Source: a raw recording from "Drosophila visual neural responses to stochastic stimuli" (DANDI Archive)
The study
The authors image neurons of the motion-detection circuit in the optic lobe of living Drosophila while the flies view visual stimuli. They alter ion channel expression in single cell types to ask how the timing of excitatory and inhibitory inputs relates to the speed tuning of motion detection. Mi1 is a medulla neuron that gives excitatory input to the direction-selective T4 cells.

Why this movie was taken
It is one of many recordings collected to measure the responses of Mi1 in control and manipulated flies. This one is a control female with no manipulation listed (Mi1_GC6f). Mi1 neurons express GCaMP6f (brighter when calcium rises), imaged by two-photon microscopy at 930 nm. One greyscale fluorescence panel. The 59.69 s clip is an excerpt (raw frames 1581-2360 of 10105), with 4 raw frames averaged into each of 195 frames, about 0.31 s apart at the stated 13 Hz (the file's series header says 3 Hz, taken to be an error). Lightly smoothed, fixed contrast, enlarged 2x; apparently already motion-corrected, so jumps or black margins may appear. Horizontal stripes or uniform flicker are probably stray stimulus light. Stimulus content and timing in this clip are not stored; scale and orientation are unknown. The clip was not chosen for its content and may be uneventful.

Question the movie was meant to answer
Does calcium in control Mi1 neurons change over time during a visual stimulus session, and if so, where and how fast?

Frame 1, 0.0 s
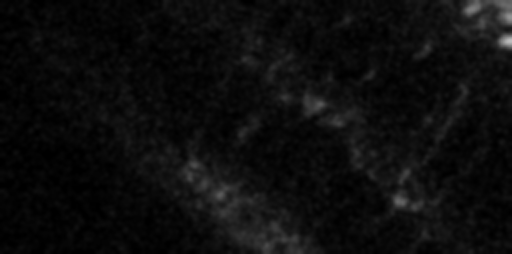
Mi1 neurons carry the ON signal, brightening, into the fly's motion pathway. From other work, each medulla column holds one Mi1, with its cell body in the outer cortex and a neurite running down the column, arborising mainly in layers M1, M5 and M9-10. Glutamate from L1 inhibits Mi1, so when light rises and L1 releases less, Mi1 depolarises, calcium enters its terminals, and it releases acetylcholine onto T4 dendrites in M10. T4 compares this excitation with differently timed inhibition, so the speed of Mi1's rise and decay helps set which motion speeds T4 prefers. GCaMP6f reports that calcium, and this unmanipulated female supplies the control.

Here Mi1 arbors appear as two roughly parallel bands, one broad and diffuse, the other patchy, consistent with two medulla layers holding the terminals of many columns. Fine processes cross the dark neuropil between and beyond them, probably neurites linking layers or leading to somata. The compact bright bodies at the edge, beyond the patchy band, may be Mi1 somata, though autofluorescent tissue is possible. Most arbors are dim, suggesting low calcium, but brightness also depends on GCaMP expression and focus, so a single frame cannot separate rest from response.

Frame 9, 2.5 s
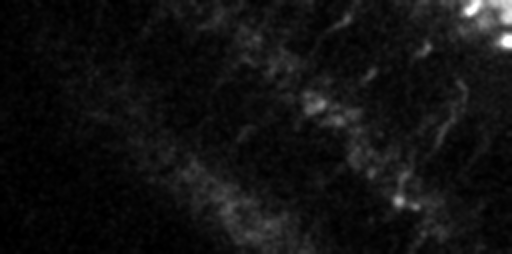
Mi1 calcium probably fell and recovered in the terminals while building up at the soma end. The broad band loses about half its signal between 0.3 and 0.9 s, stays low to 1.8 s and refills by 2.5 s. If the compact bodies are somata, this band lies farther from the cortex and is probably the M9-10 output layer, so the excitation reaching T4 would have dropped and returned with it. A wide-field darkening followed by brightening could do this: L1 glutamate would hyperpolarise Mi1, then release it. The drop within about 0.6 s is compatible with GCaMP6f decay.

The patchy band dips less and ends about 1.6 times brighter than it began, while the putative somata nearly double and the soma-side neurites brighten by half. A rise this large makes plain autofluorescence unlikely. Cell bodies and neurites, far from the synapses, may build up calcium more slowly and follow a fast dip less. The main arbor clusters keep their places throughout, so the rise does not need tissue movement to explain it.

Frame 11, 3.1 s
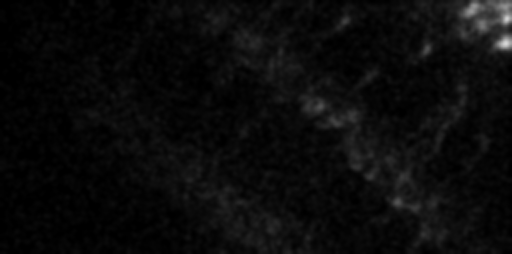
Mi1 calcium probably falls in every compartment within 0.6 s, as expected if renewed L1 glutamate hyperpolarises many columns together. The broad band, the likely M9-10 output layer, drops most, losing about half its signal between 2.5 and 3.1 s. The patchy band and long neurite lose more than a third, and the putative somata about 30%. All of them have already begun to fall at 2.8 s, so the decline is shared along the cells and steepest at the terminals that excite T4. Larger cell bodies would be expected to clear calcium more slowly.

The thin neurites look shorter or broken as they dim, and the soma-side bodies shrink to smaller bright spots. A weaker signal does this to structures close to the photon-noise limit, and the patchy band's clusters keep their places, so there is little reason to think the tissue moved. Two averaged frames show that the fall is fast, but without knowing when the light changed they cannot time Mi1's decay.

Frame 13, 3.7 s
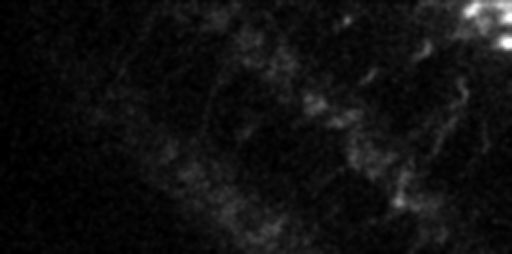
Mi1 calcium probably rises in every compartment at once. As light increases, less L1 glutamate would reach Mi1 across many columns, and M9-10 terminals would excite T4 again. About 70% of the rise is complete by 3.4 s in the broad band, the likely output layer, in the patchy band and in the putative somata alike, and all are near their maximum by 3.7 s. No compartment leads at this sampling, so calcium spreading from one end of the cells to the other, if it occurs, takes less than one averaged frame.

The output layer gains proportionally most, rising almost 80% while the patchy band and somata gain about 40%. The fall and the rise both take about 0.6 s, which GCaMP6f can follow and which would suit a fluctuating light. The soma-side neurites follow the same courses as before and become easier to see as they brighten, as do thin fibres crossing between the layers, as a calcium rise in fixed processes predicts.

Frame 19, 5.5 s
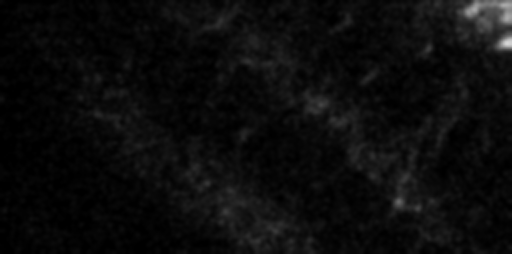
Mi1 calcium dips and rebounds once more, then falls at the soma end ahead of the output layer. Both layers dim by about a quarter to a third at 4.3 s. The patchy band, neurites and putative somata are almost back by 4.6 s and peak at 4.9 s, while the broad band, the likely M9-10 output layer, takes until 4.9-5.2 s. From 4.9 to 5.5 s the patchy band and somata lose about 40% and the long neurite more than half. The output layer has not fallen at 5.2 s and loses about a quarter by 5.5 s, so drive to T4 may outlast the signal at the soma end. The terminals need not copy the rest of the cell: in other work Mi1's M9-10 arbors also see a weak local glutamate signal of their own (PMC6845231).

The long neurite sinks toward the noise as its signal halves, without changing course. The dips at 3.1, 4.3 and 5.5 s are about 1.2 s apart, but three dips sampled every 0.31 s cannot establish a rhythm.

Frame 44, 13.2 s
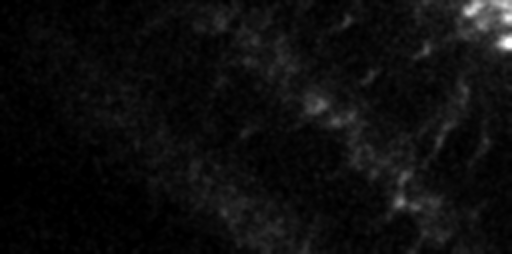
Mi1 passes from a quiet state into an active one, and mainly the soma end shows it. From 5.8 to about 10.2 s the patchy band, soma-side neurites and putative somata stay low. Between 10.2 and 11.4 s they rise together, each by roughly one and a half times or more, and they stay high to 13.2 s, much as they were from 2.2 to 5.2 s. The broad band, the likely M9-10 output layer, dips at 10.5 s as this begins, then averages only about 10% above its quiet level, so mean drive to T4 may change little. The same arbor clusters and neurites are present in both states, as calcium predicts and a change of depth would not.

The tissue-free background glows faintly and flickers more between frames during both active periods than between them, with almost the same mean. This is probably stray stimulus light, so a flickering display may be alternating with a steady one. Mi1 is excited by brightening, and its response is rectified relative to its glutamate input in other work (PMC6845231), so flicker could raise its average calcium without any rise in mean light.

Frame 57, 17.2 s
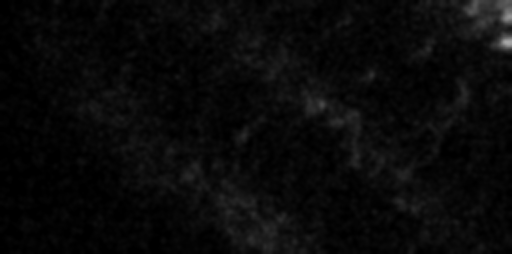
Mi1's active state ends abruptly at the soma end and lingers in the output layer. Both layers and the putative somata stay high from 13.2 to 15.1 s, apart from a sharp shared dip at 14.2 s and an equally fast recovery, as a brief return of L1 inhibition would give. By 15.4 s, one averaged frame later, the somata have lost about 40% and the patchy band and long neurite nearly 30%. They then stay level for about 1 s and sink further by 17.2 s.

The broad band, the likely M9-10 output layer, dips only a little at 15.4 s and is strong again from 16.0 to 16.6 s before it fades, so T4 may still be receiving excitation for a second after the soma end has quietened. Calcium handling may differ between terminals and cell body, or local inputs may hold the terminals up.

This fall comes about 10 s after the one at 5.5 s, and the background flicker quietens again with it, as an alternation between flickering and steady light would predict. The long neurite's side branch lies where it did in the active state, so it belongs to the cells and does not mark drift.

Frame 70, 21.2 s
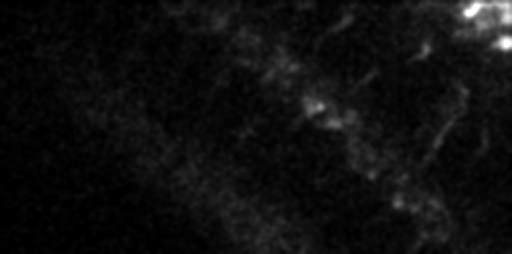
Mi1 rests for about 3 s and then becomes active again in every compartment. Signal is lowest from 17.5 to 18.2 s, recovers a little in both layers at 18.5-18.8 s and sinks again by 20.3 s. From 20.3 to 21.2 s the patchy band, long neurite and putative somata all slightly more than double. The broad band, the likely M9-10 output layer, starts from a trough at 20.3 s and rises by about two-thirds, so both ends of the cells take part and T4 probably receives more excitation than at the trough.

The clusters and neurites that brighten are the ones seen before, and the long neurite keeps its course as it emerges from the noise, which favours calcium. The rise follows the one at 10.5-11.4 s by about 10 s, again as the background flicker grows. A repeating stimulus block, in which flicker transiently relieves L1 inhibition over and over, is therefore the likeliest cause. The soma end climbs steadily for about 1 s, probably because calcium accumulates there over several brightenings.

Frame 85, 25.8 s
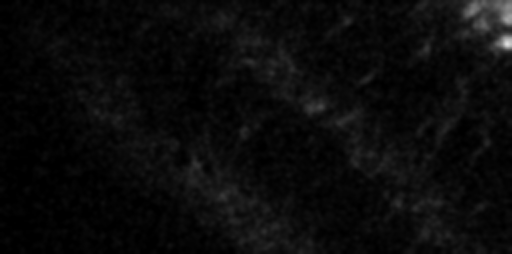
Mi1 stays active for about 4 s, then quietens together. From 21.2 to 25.2 s the patchy band and neurites fluctuate around a high level, and the putative somata climb another fifth after 23.4 s, as slow accumulation of calcium would produce. The broad band, the likely M9-10 output layer, stays near its usual level and rises with the patchy band in two brief peaks, at 23.7-24.0 s and 25.2 s. Shared peaks of this kind are what a brightening that relieves L1 inhibition across many columns should give, and they would briefly excite T4 more.

Between 25.2 and 25.8 s the patchy band and somata lose about 40% and the long neurite half, while the output layer loses about 30%. This repeats the falls after 4.9 and 15.1 s: each is immediately preceded by strong signal in every compartment, and they are about 10 s apart. The end of a flickering stimulus block is the best explanation. The neurites fade where they lie and the main clusters stay put, so the fall is mostly calcium, although 0.31 s averaging still limits how well its decay can be timed.

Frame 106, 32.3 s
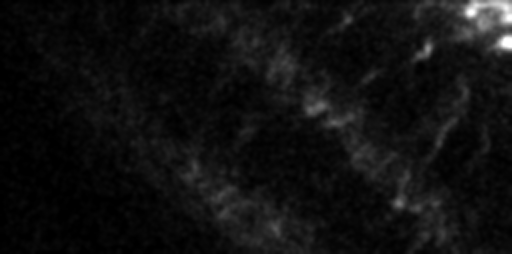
Mi1 rests again and then re-enters its active state, soma end first. From 26.5 to about 29.5 s the patchy band, neurites and putative somata stay low, while the broad band, the likely M9-10 output layer, fluctuates around its usual level. The somata and the short process near them begin to climb at about 30 s. The output layer then drops to about half, with its trough at 31.1 s, and only at 32.3 s do both layers become bright together, with the patchy band's clusters in place.

The trough in the terminals also came at the start of the earlier active periods, near 10.5 and 20.3 s. Light flickering below its mean could cause it: in other work, activating L1 lowers calcium in Mi1's M8-10 arbors below rest (PMC6079023). Drive to T4 would then dip before it rises. The soma end may follow this less because it integrates over longer times.

The active state again begins about 10 s after the last. The long neurite becomes visible along its old course as its signal doubles, so better focus is not needed to explain the change.

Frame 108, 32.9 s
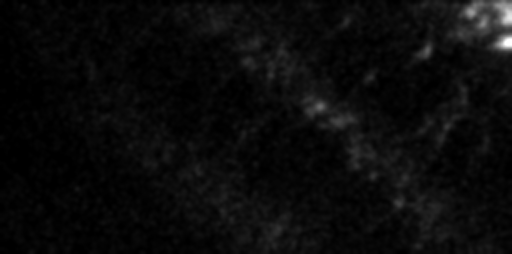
Mi1 signal falls in both layers within about 0.6 s of the shared rise, as expected if renewed L1 glutamate hyperpolarised many columns and terminal calcium dropped. The broad band, the likely M9-10 output layer, loses about a third by 32.6 s and more than 40% by 32.9 s. The patchy band and long neurite lose about a third, with the brightest arbor clusters still in place. Excitation onto T4 would have been brief, and the speed is compatible with GCaMP6f decay.

The putative somata lose less than a fifth and remain well above their resting level, so this is a fluctuation within the active period and not its end. The difference suggests that terminals and arbors track fast changes in drive more closely than the cell bodies. The fork seen as the long neurite fades is its side branch, which stays at the same place and becomes noticeable as the main process dims. Without the stimulus time and with only two averaged frames, the fall gives an upper limit for speed and no decay constant.

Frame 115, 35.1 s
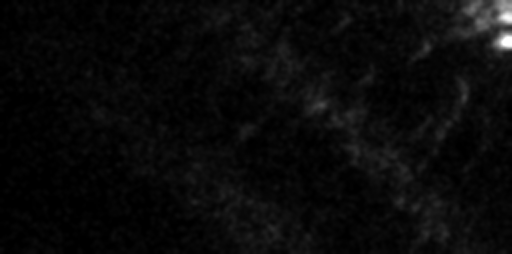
Mi1's somata and arbors part company within the active period. The compact body at the edge brightens by about a third between 32.9 and 34.2 s and remains high at 35.1 s. The patchy band fluctuates modestly until 34.5 s, then loses about a third by 34.8 s. The broad band, the likely M9-10 output layer, is nearly flat until 34.2 s and then sinks to well below its usual level. Returning L1 inhibition could lower calcium in the arbors quickly, reducing excitation onto T4, while calcium that has built up in the soma clears more slowly.

The background flicker continues through these seconds, so a run of darker stimulus values is a plausible reason for the arbors to dim before the active period ends. The long neurite alternates between smooth and kinked from frame to frame, but its mean course is unchanged and such changes are no larger than photon noise at this brightness. They do not show that neurites remodel or that the tissue moved.

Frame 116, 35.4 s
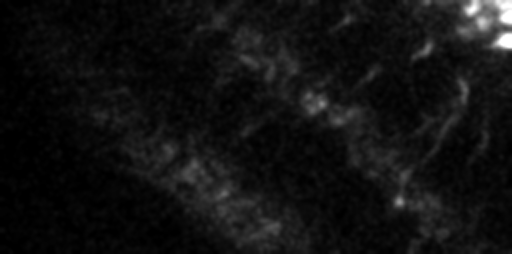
Mi1 signal jumps in every compartment within one averaged frame, giving the brightest output layer so far. The broad band, the likely M9-10 output layer, rises almost threefold to a clumped texture. The patchy band and long neurite nearly double with their arbor clusters in place, and the putative somata, already high, gain about a quarter. Relief from L1 inhibition across many columns could raise terminal calcium this fast, since GCaMP6f can report a rise within about 0.3 s, and T4 would receive a strong pulse of excitation. The gain is largest in the terminals and smallest in the somata, as expected if arbors follow fast changes in drive and somata integrate them.

Comparable peaks across the cells came at 4.9, 15.1 and 25.2 s, so this is the fourth at about 10 s intervals. A step at a fixed point in a repeating stimulus is the likeliest cause. The side branch and the fibre between the layers stand out because they brighten too; they lie where they were before. The long neurite can be followed to a bright spot at the patchy band, supporting that band as the layer nearer the somata.

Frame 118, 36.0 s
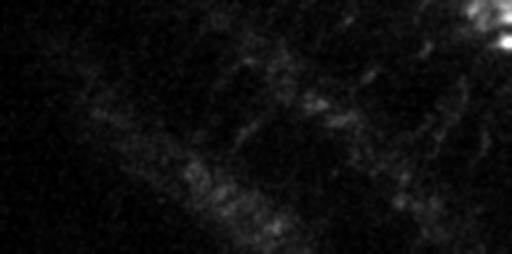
Mi1's soma-side compartments lose most of the arbor signal they gained at 35.4 s, while the output layer holds on. By 36.0 s the patchy band and putative somata have dropped about 30% and the long neurite about 40%. The broad band, the likely M9-10 output layer, loses only about a sixth and keeps its clumped texture, and the fibre joining the layers stays strong. Excitation onto T4 may therefore continue after the soma end begins to quieten.

The same order followed the peaks at 4.9 and 15.1 s, when the output layer also outlasted the patchy band, and the background flicker is settling again here. A repeated order tied to the stimulus is more readily explained by calcium handled differently in M9-10 terminals than by chance tilting of the tissue. Slower removal or local input could keep terminal calcium up; the movie cannot tell these apart. The kinked, branching look of the long neurite comes with its falling signal and its fixed side branch.

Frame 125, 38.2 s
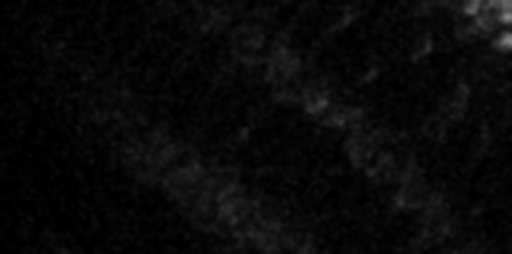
Mi1 returns to its quiet state in every compartment over about 2 s, so calcium is probably falling throughout the cells and drive to T4 easing. The broad band, the likely M9-10 output layer, is high again at 36.3 s, drops by more than a third by 36.9 s, partly recovers at 37.5 s and reaches half its 36.3 s level by 38.2 s. The patchy band loses about a third over the same time with its main clusters in place. The putative somata fall furthest, by about 60%, with only a small rebound at 37.5 s.

Both ends fall together, as removal of flickering drive would predict, and the background is now steadier. The small rebound at 37.5 s appears in the layers, neurites and somata alike. The decline is slower than GCaMP6f decay itself would require, so calcium clearing gradually, especially from the cell bodies, probably sets its pace. The fibre between the layers and the long neurite dim in place and become patchy as they approach the noise.

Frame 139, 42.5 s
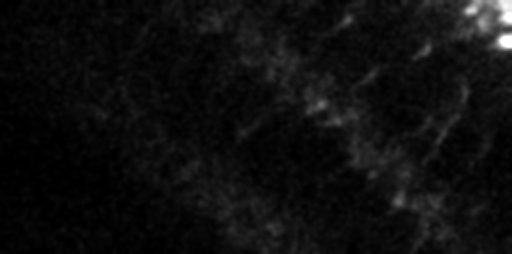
Mi1 rests until about 40 s and then becomes active again, with the soma end rising while the output layer dips. The putative somata climb from 40.6 s and have more than doubled from 40.0 s by 42.5 s. The patchy band follows with fluctuations and is brightest at 42.5 s. The broad band, the likely M9-10 output layer, holds its level to 40.3 s, falls by nearly half at 40.9 s and stays mostly low until it recovers at 42.5 s. Excitation onto T4 would dip at the start and return at the end of this interval.

A trough in the terminals near 10.5, 20.3 and 31.1 s also marked the start of an active period, and the background flicker again grows here. The soma end has now risen near 10.8, 20.9, 31.4 and 41.2 s, close to 10 s apart. A repeating stimulus block that begins with darker light is a plausible cause: L1 would first lower terminal calcium, while the somata accumulate calcium over later brightenings. The long neurite's breaks and fork belong to a weak signal in fixed processes.

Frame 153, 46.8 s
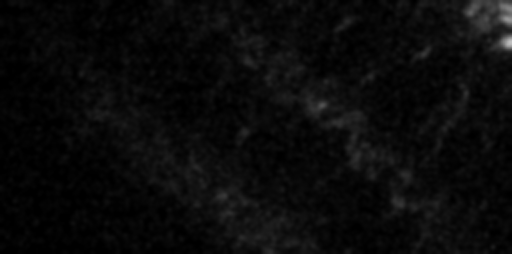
Mi1 peaks in both layers at 45.2 s and then leaves its active state. From 42.8 to 44.3 s the patchy band declines and the broad band, the likely M9-10 output layer, stays weak, while the putative somata remain high. By 45.2 s the output layer has nearly doubled and the patchy band is as bright as at any earlier time, with its main clusters in place. Relief from L1 inhibition would do this and excite T4. The long neurite keeps its course as it brightens and then fades, as calcium changing in a fixed process predicts.

By 45.8 s the somata and patchy band have lost about 40%, while the output layer has lost a quarter and fades more slowly to 46.8 s. This order has followed each of the earlier peaks, at 4.9, 15.1, 25.2 and 35.4 s, which are all about 10 s apart, so the terminals consistently outlast the soma end when the flickering block ends. The brightest edge body shows a tapered extension toward the neuropil, which supports its being a soma with its primary neurite, as does its signal following the same cycle.

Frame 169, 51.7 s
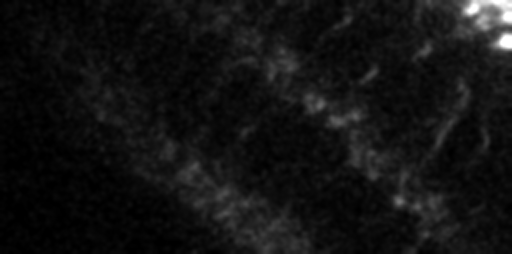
Mi1 rests for about 3 s and then becomes active again, soma end first. From 47.1 to 50.2 s both layers only flicker weakly, and the putative somata sink to their lowest level of this period. The somata start to climb at 50.5 s and have almost tripled by 51.1 s, with the patchy band following. The broad band, the likely M9-10 output layer, is in a trough at 50.8 s and stays low to 51.4 s, then more than doubles in one averaged frame at 51.7 s, when the patchy band also jumps with its clusters in place. T4 would get little excitation at first and then a strong pulse.

This is the fifth entry into the active state since the first quiet period, each about 10 s after the last, with an output-layer trough at the start and the background flicker growing again. Regular timing of this kind points to repeated stimulus blocks. The long neurite and its side branch brighten along the courses they had in earlier active periods, which supports calcium rising in fixed processes.

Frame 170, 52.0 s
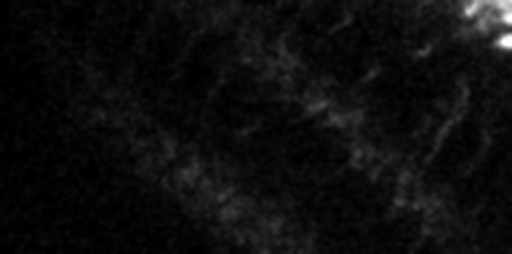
Mi1 signal falls one averaged frame after the shared rise, which could mean L1 inhibition is returning, calcium is dropping and drive to T4 is easing. The patchy band and the broad band, the likely M9-10 output layer, each lose about 30%, while the long neurite and putative somata lose a little over a fifth. The two arbor layers therefore behave alike, and the somata remain far above their resting level, so this is a fluctuation within the active period. GCaMP6f can begin to decay in 0.3 s, but one step does not make a decay curve.

Arbors that drop more than somata fit a fast change of synaptic drive, filtered by slower calcium handling in the cell body. Faint fibres between the layers and the streaky look of the patchy band are within the variation expected from few photons. The edge body stays bright with its tapered extension, consistent with a soma that is still loaded with calcium.

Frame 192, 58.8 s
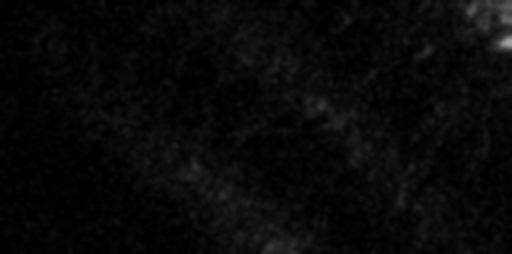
Mi1 stays active to 55.4 s, then returns to rest. Both layers peak together at 53.2 s, drop sharply at 53.8 s, when the broad band, the likely M9-10 output layer, halves, and recover by 54.5 s. Such swings within 0.3-0.6 s suit changing L1 inhibition under flickering light, and T4's drive would swing with them. All compartments then peak at 55.4 s, when the putative somata are at their brightest of the movie so far.

By 56.0 s the patchy band has lost nearly half and the long neurite more than half; the somata lose a third and continue down to about 40% of their peak by 58.8 s. The output layer falls quickly too, but recovers partly, holds its usual level to 58.5 s and is low at 58.8 s. The edge body keeps its tapered shape as it dims, as falling calcium predicts.

The 55.4 s peak and fall come about 10 s after those at 45.2 s, the sixth in a regular series, and the background flicker settles afterwards. Rises within the active period, such as 51.7 and 53.2 s, are extra fluctuations and do not break the series.

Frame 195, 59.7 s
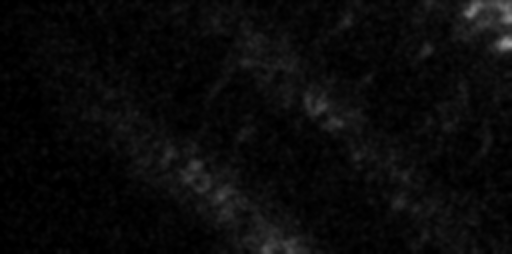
Mi1 remains in its quiet state as the clip ends. The broad band, the likely M9-10 output layer, is low at 59.1 s and recovers by almost half at 59.4-59.7 s, and the patchy band gains about a fifth with its clusters in place. The putative somata and long neurite hardly change. This is the size of fluctuation seen in earlier quiet periods, so it may be a small, brief gain in drive to T4 and is not the start of an active period, which the 10 s spacing would place a little later.

A ring-like profile stands out in the output layer at 59.7 s, perhaps terminal branches around a column's centre, though chance grouping of bright clumps is possible. The long neurite stays faint because its signal is low.

Control Mi1 fluorescence therefore changes on two scales. It fluctuates within 0.3-0.6 s in both layers, and about every 10 s the soma end rises and falls by roughly twofold. The regularity and the matching background flicker point to the stimulus, although its content is not recorded.

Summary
Mi1 neurons turn brightening into excitation for motion detection. From other work, a light increase lowers L1 glutamate release, Mi1 depolarises, and its M9-10 terminals release acetylcholine onto T4. Here Mi1 arbors form a broad band, probably the M9-10 output layer, and a patchy band nearer the putative somata. Mi1 alternates between active and quiet states of about 5 s each, repeating every 10.1 s through the clip. In the active state the patchy band is about 1.6 times brighter than in the quiet state, and the soma-side neurites and somata about twice as bright. The output layer's mean differs by only about 10%, but it dips near the start of each active period (near 10.5, 20.3, 31.1, 40.9 and 50.8 s). Strong signal in all compartments (near 4.9, 15.1, 25.2, 35.4, 45.2 and 55.4 s) comes just before the soma end falls, and the output layer usually fades later.

Both layers also fluctuate together within 0.3-0.6 s, with larger swings in the active state. The same arbors and neurites, including a side branch of the long neurite, are present in both states, and frame-to-frame changes in their outlines are close to photon noise, so most of the change is probably calcium and not tissue moving through focus.

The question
Yes, calcium in control Mi1 very probably changes, on two timescales. Over the 10 s cycle, the soma end and patchy band rise within about 1-2 s and complete about two-thirds of their fall within 0.6 s; the output layer takes about 2 s to settle. Faster rises and falls take one or two averaged frames in both layers.

The cycle is probably driven by the stimulus. The tissue-free background flickers about 2.4 times more in the active periods, with no change in its mean, as stray light from a flickering display alternating with a steady one would do. Three other control flies show fluorescence rhythms of 9-10 s, weaker than this one, and in one of them the background also flickers more when the somata are brighter. The stimulus record is missing, there is no calcium-independent marker, and 0.31 s averaging cannot resolve Mi1's fast response, so small depth shifts and the exact link to light remain untested.

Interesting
Soma-end calcium rises during flicker although mean stray light does not. Mi1 is rectified relative to its glutamate input in other work (PMC6845231), so brightenings may add more calcium than darkenings remove. Presenting flicker of different contrasts at one mean would test this.

The output layer keeps nearly the same mean but swings more. Its calcium may move both above and below rest: activating L1 lowers calcium in Mi1's M8-10 arbors in other work (PMC6079023). Slower clearance in the somata could explain why they accumulate calcium instead. This is a guess; imaging all layers of single Mi1 cells faster, with a red reference marker, would test it.

One straight piece of neurite changes more (2.4 times) than the bend it seems to join (1.7 times). They may belong to different cells, or a small depth shift may add to the calcium signal. Sparse labelling would separate these. The ring-like profile at 59.7 s may be branches around a column's centre, with low confidence.

